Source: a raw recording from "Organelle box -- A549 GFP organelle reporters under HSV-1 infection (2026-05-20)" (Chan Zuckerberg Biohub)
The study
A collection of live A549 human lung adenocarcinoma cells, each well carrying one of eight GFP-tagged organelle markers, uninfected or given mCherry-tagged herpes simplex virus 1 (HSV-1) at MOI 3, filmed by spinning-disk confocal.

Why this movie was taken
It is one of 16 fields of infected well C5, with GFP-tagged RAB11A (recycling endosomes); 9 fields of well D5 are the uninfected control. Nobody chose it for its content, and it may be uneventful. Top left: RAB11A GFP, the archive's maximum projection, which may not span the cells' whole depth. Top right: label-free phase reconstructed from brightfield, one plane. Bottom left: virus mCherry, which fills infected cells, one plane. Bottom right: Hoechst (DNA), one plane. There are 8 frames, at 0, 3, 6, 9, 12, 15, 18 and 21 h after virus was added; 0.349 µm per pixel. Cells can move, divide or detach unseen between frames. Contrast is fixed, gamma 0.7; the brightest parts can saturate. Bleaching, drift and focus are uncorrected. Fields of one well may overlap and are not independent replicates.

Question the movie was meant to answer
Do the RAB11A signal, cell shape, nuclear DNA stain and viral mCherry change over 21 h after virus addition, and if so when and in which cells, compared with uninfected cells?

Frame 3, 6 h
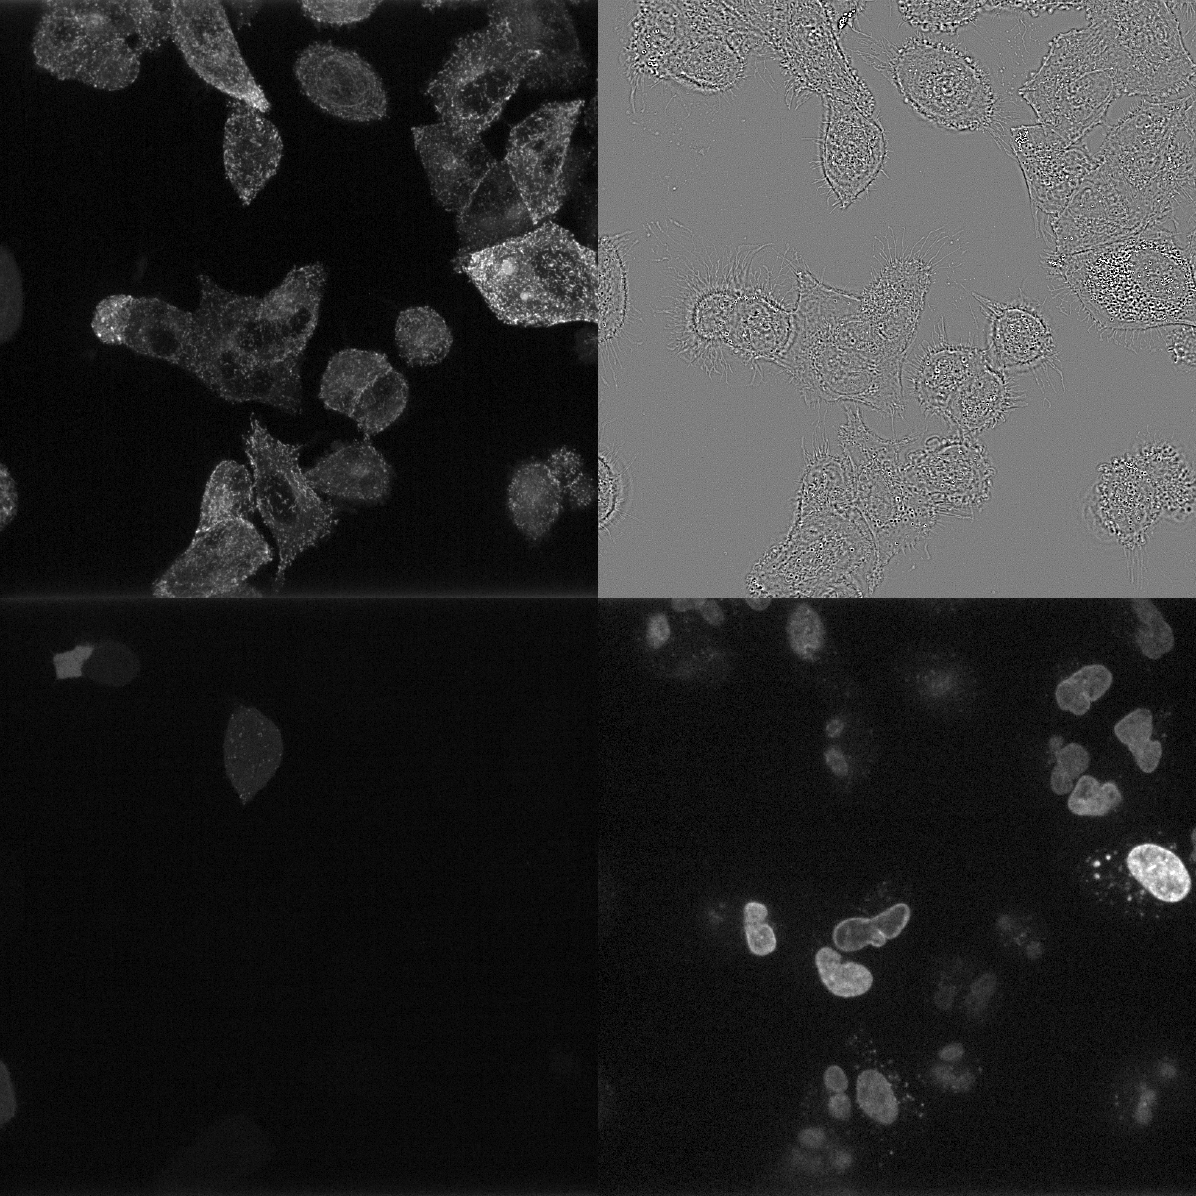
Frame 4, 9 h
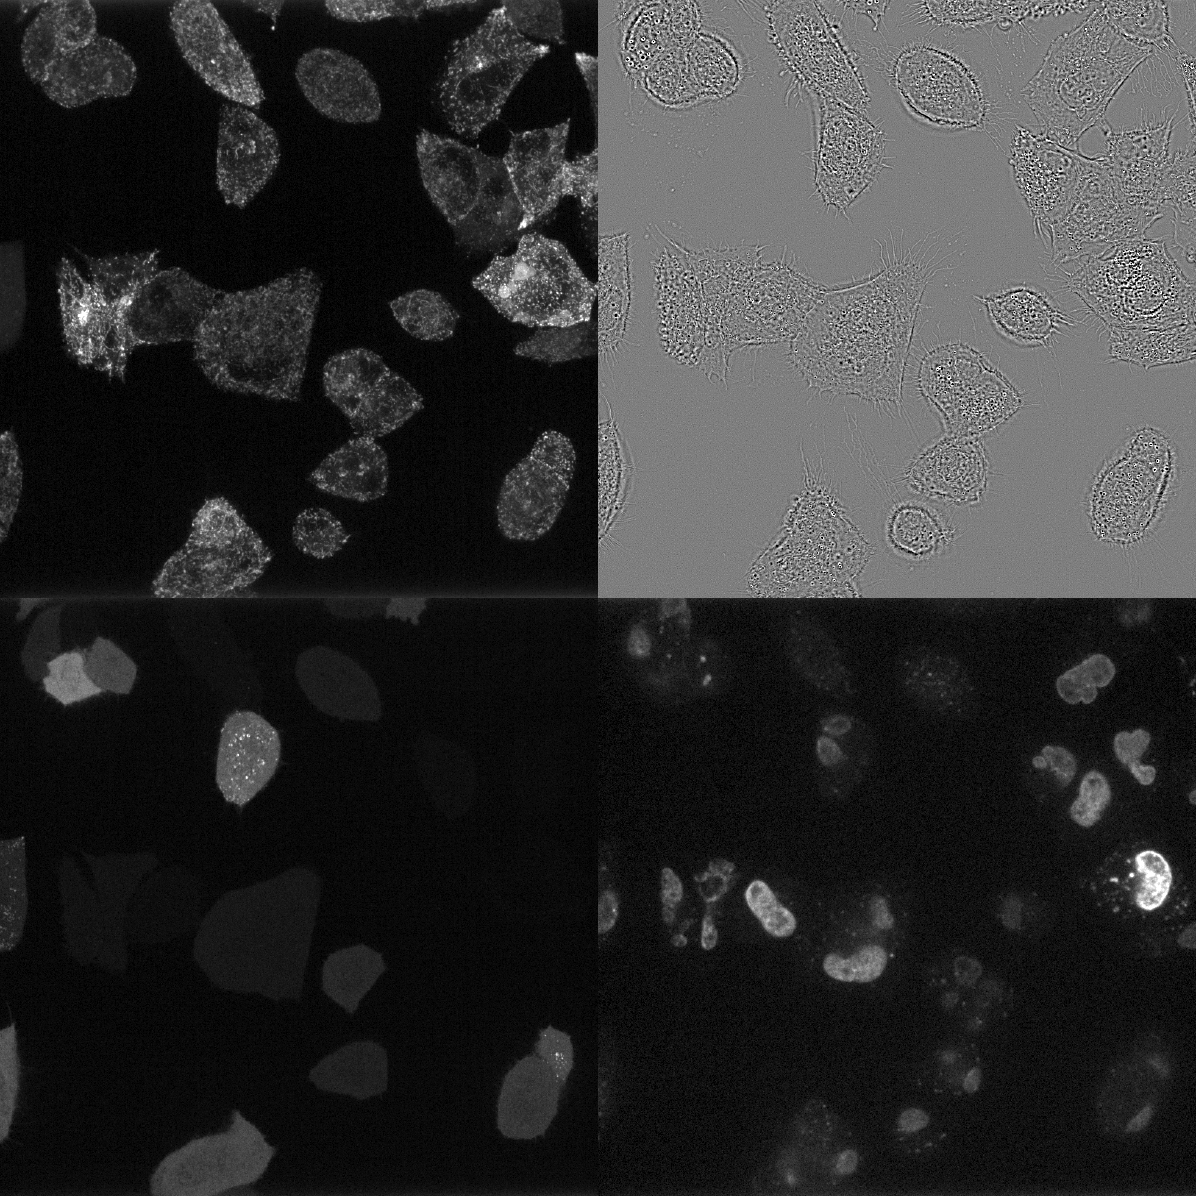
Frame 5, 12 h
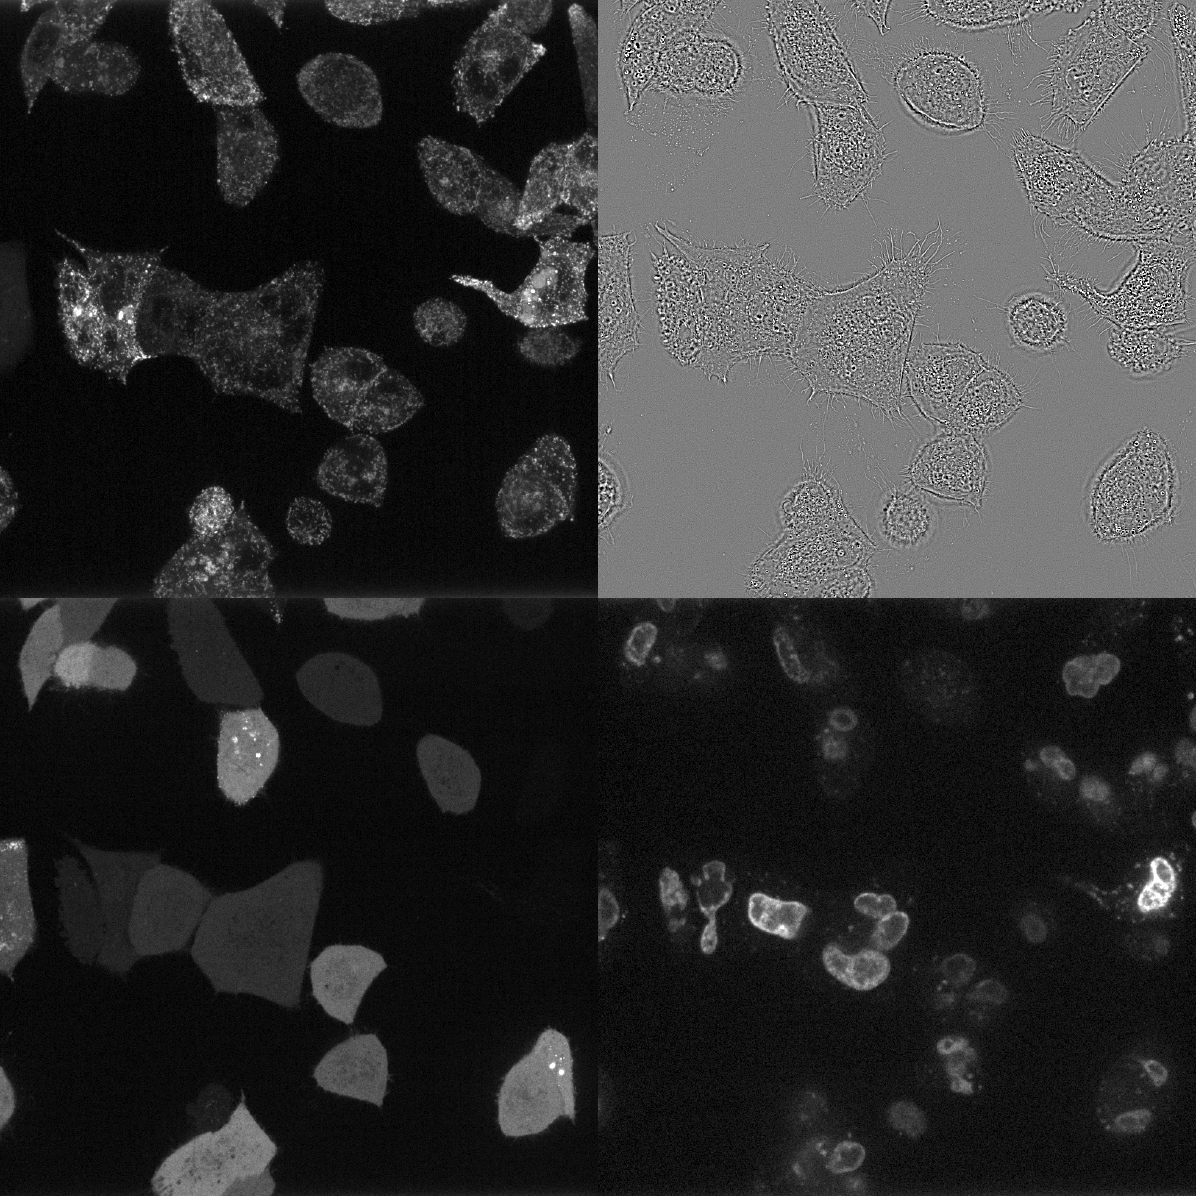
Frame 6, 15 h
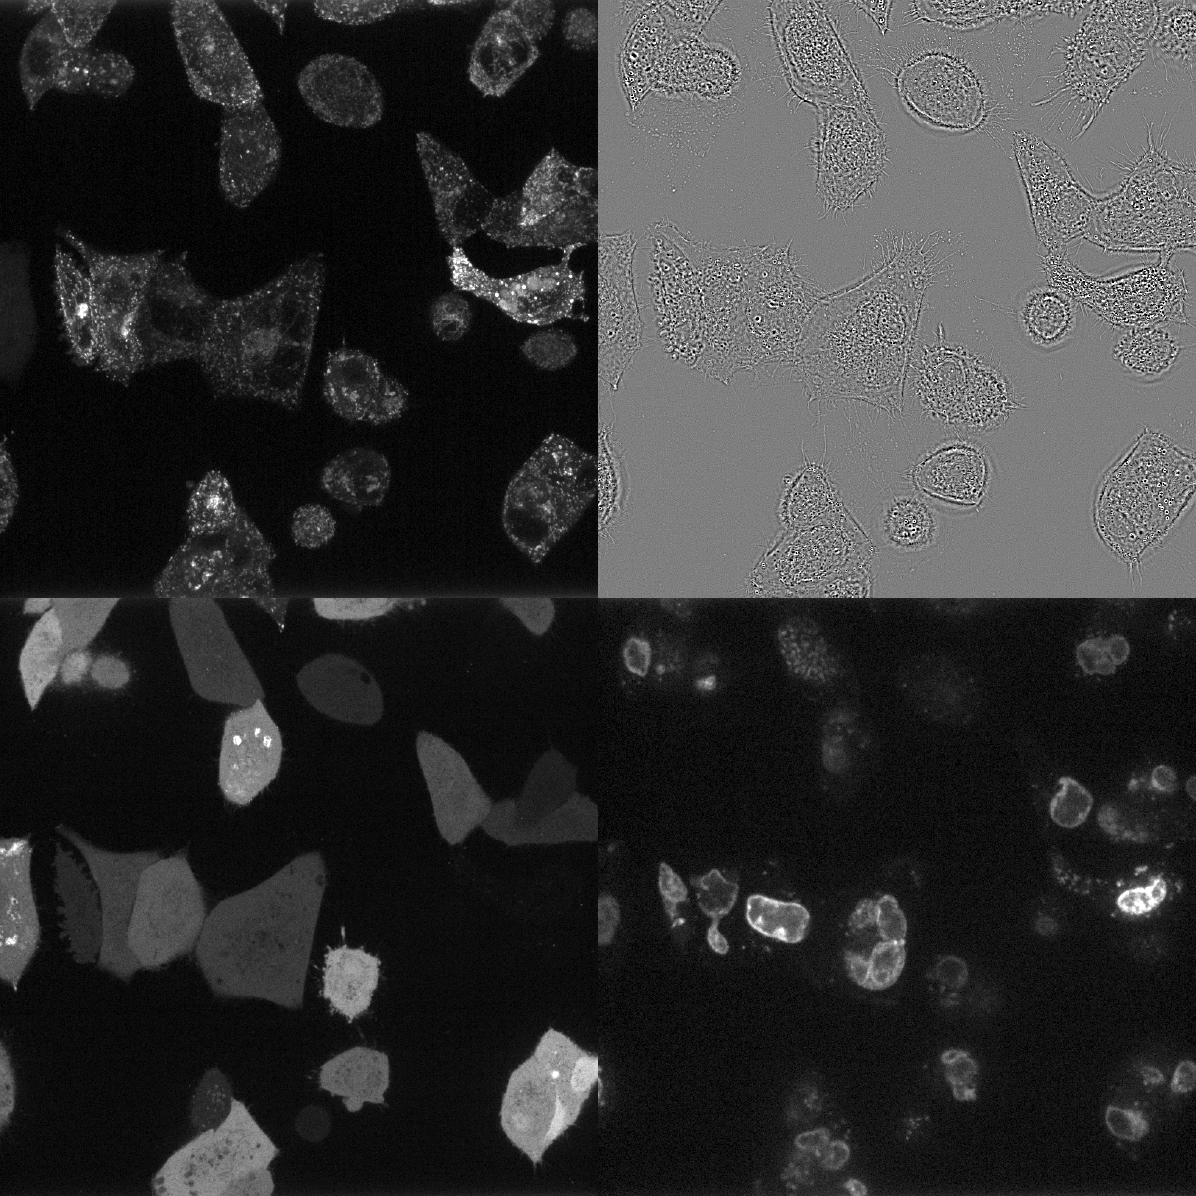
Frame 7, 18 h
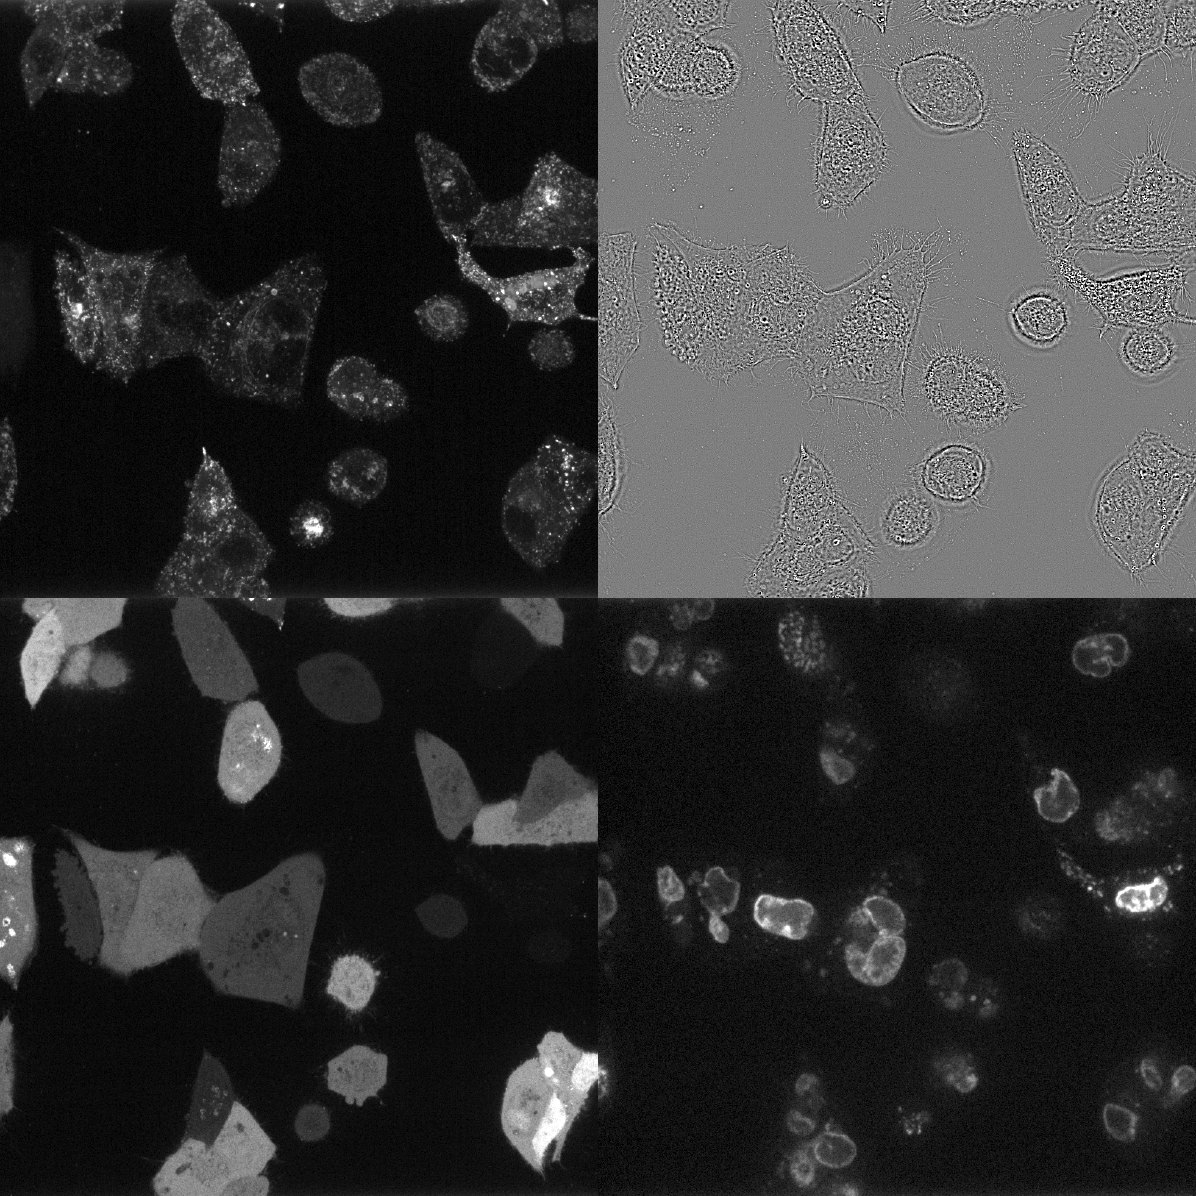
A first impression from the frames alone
RAB11A clustering may be a stage near the start of viral expression in each cell, not a function of mCherry level. Seen: RAB11A is coarse in the left pair and triangular cell at 9 h, when their mCherry first appears, and one of the left pair's two clusters has faded by 18 h. The small lower cell forms one tight cluster at 18 h while its mCherry is still low. The right cluster gathers juxtanuclear patches at 18-21 h, after its 15 h onset. Spread central cells stay fine at higher mCherry. Inference: endosomes may be drawn inward during a limited window around onset, which would hide any relation to reporter level when cells are pooled by clock time. The doublet (late spots) and central cells (never clustered) do not fit well, and rounding could compact endosomes.

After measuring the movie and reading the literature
Recycling endosomes clump in some herpes-infected cells
In 11 of 34 tracked cells from one herpes-infected well, recycling endosomes marked by RAB11A were seen to gather into a bright clump that mostly remained, but its timing could not be tied to the start of viral expression in each cell.

The test this idea most needs came out against it: timing of RAB11A clustering follows clock time in the infected well at least as well as each cell's own onset of viral expression. What survives is narrower. In 11 of 34 tracked infected cells, confirmed by eye, recycling endosomes gathered into a bright cluster, which mostly lasted.

RAB11A normally marks scattered endosomes with a weak focus near the nucleus. HSV-1 takes its envelope partly from recycling endocytic membrane, so a change is plausible. Most of the named cells behave as the first reader wrote. The small lower cell was round and fine through 15 h, when mCherry appeared, and held one cluster at 18 h and 21 h. The right cluster did the same. The left pair was clustered in its onset frame, and one cluster faded. The triangular cell was misread: at 9 h it was neither clustered nor mCherry-positive.

I segmented cells by mCherry in four fields and tracked them backwards. Spot contrast was flat to onset; the fraction of cells above threshold went from 9% at onset to 30% at +3 h and 45% at +6 h, then stopped rising. Seventeen of 34 crossed the threshold; of 13 viewed, 11 were convincing. Nine of ten testable confirmed clusters were still above threshold at 21 h. This is a step, not the proposed brief window. No relation to reporter level was detected. Uninfected cells showed no trend, but were segmented differently, not tracked and denser.

Several results weaken the reading. At 9 and 12 h mCherry-negative cells scored higher than positive ones, partly through contaminated masks. Four peaks precede onset. The cell median fell by a third after onset, and contrast rose with mask area, so some of the average trend is not a brighter spot. Field C_5_6 gave 0 of 4. One mCherry-negative cell carries RAB11A-bright bodies. Maximum projection of taller cells may add to apparent gathering, although the small cell was round before it clustered. All infected fields are one well.

Cause, centrosome position and link to virus assembly are untested. The nearest opened paper, PMC7948757, already shows Rab4a and EEA1 endosomes gathering by the nucleus and later re-spreading in staged HSV-1-infected fibroblasts. What is left is RAB11A, in A549 cells followed individually, with little re-spreading by 21 h: a modest extension of a known pattern. Seven searches found no report of it, a limited test.

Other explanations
1. Limited window around onset (first reader): not supported. No average rise at onset; a plateau after it; 9 of 10 testable confirmed clusters last to 21 h. One left-pair cluster does fade, and 3 h frames could miss a short window. 10%.
2. Time in the infected well (medium, stress, imaging) rather than each cell's own stage: not excluded and favoured by the regression; uninfected fields on the same schedule show no trend. 25%.
3. Rounding or shrinkage alone: no support. C is unrelated to solidity (0.01, CI -0.13 to 0.15) or circularity (|rho| <=0.28, p>0.1); the small lower cell was round and fine at 9-15 h before it clustered. But one cell is not a matched round-versus-spread test. 10%.
4. Measurement or projection artefact: neighbour contamination, mask growth and dimmer surroundings inflate C in some cells; the maximum projection can stack endosomes of a taller cell, and may lose depth. It could produce part of the average trend. It is a poor account of a round cell going from fine to one tight cluster, at fixed display contrast. 10% for the visible clusters.
5. Chance crossings: uninfected cells exceed 5 in 0-15% of measurements per frame, so some of the 17 are expected by chance over several frames; a per-cell rate was not computed.
6. Clustering without detected expression: the mCherry-negative right-edge cell has RAB11A-bright round bodies from 6 h.

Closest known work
Nearest: PMC7948757 (opened, passages read). Dual-reporter HSV-1 in human fibroblasts, MOI 3, cells sorted by their own stage. Early endosomes (Rab4a, EEA1) move beside the nucleus at stage 2, cluster at the gC-rich compartment at stage 3, re-spread at stage 4. Same: endosome clustering beside the nucleus, with staging per cell. Differs: Rab4a and EEA1, not RAB11A (no Rab11 passage returned); fibroblasts. What is left as new: RAB11A in A549 cells, the same cells followed, little re-spreading by 21 h.
PMC8262985 (opened, passages read): HSV-1 envelopment uses recycling endocytic membrane, Rab11 among the Rabs needed; CHMP4C loss makes these membranes accumulate by the nucleus. No RAB11A time course in the passages read.
PMC9262197 (abstract only): HSV-1 organelle remodelling by X-ray tomography.
PMC4810254 (abstract only): review of recycling endosomes and viruses.
PMC6692634 (opened for Rab11): only reference-list hits.

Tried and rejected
- C against mCherry level at fixed clock time: none detected; n=24-34, so a weak relation could be missed.
- C against time since onset at fixed clock time: none. Regression: clock kept, onset not.
- Same-clock negative versus positive cells: negatives higher at 9 and 12 h, partly from contaminated propagated masks; too few at 15-18 h (5 and 1).
- Circularity, solidity, area change: no support for rounding; growth in mask area goes with growth in C.
- Stricter tracks (NCC>0.6): C>5 0.11 at onset, 0.50 at +6 h, but also 0.30 at -9 h (n=10).
- Top-5% intensity share: only 0.10 to 0.13.
- Positive check: the small lower cell scores 1.6 before and 9.1-10.4 with its visible cluster, but falsely 5.1 at 12 h.
- Not done: per-cell chance rate in uninfected cells, absolute spot brightness, matched round and spread cells, other 12 infected fields.

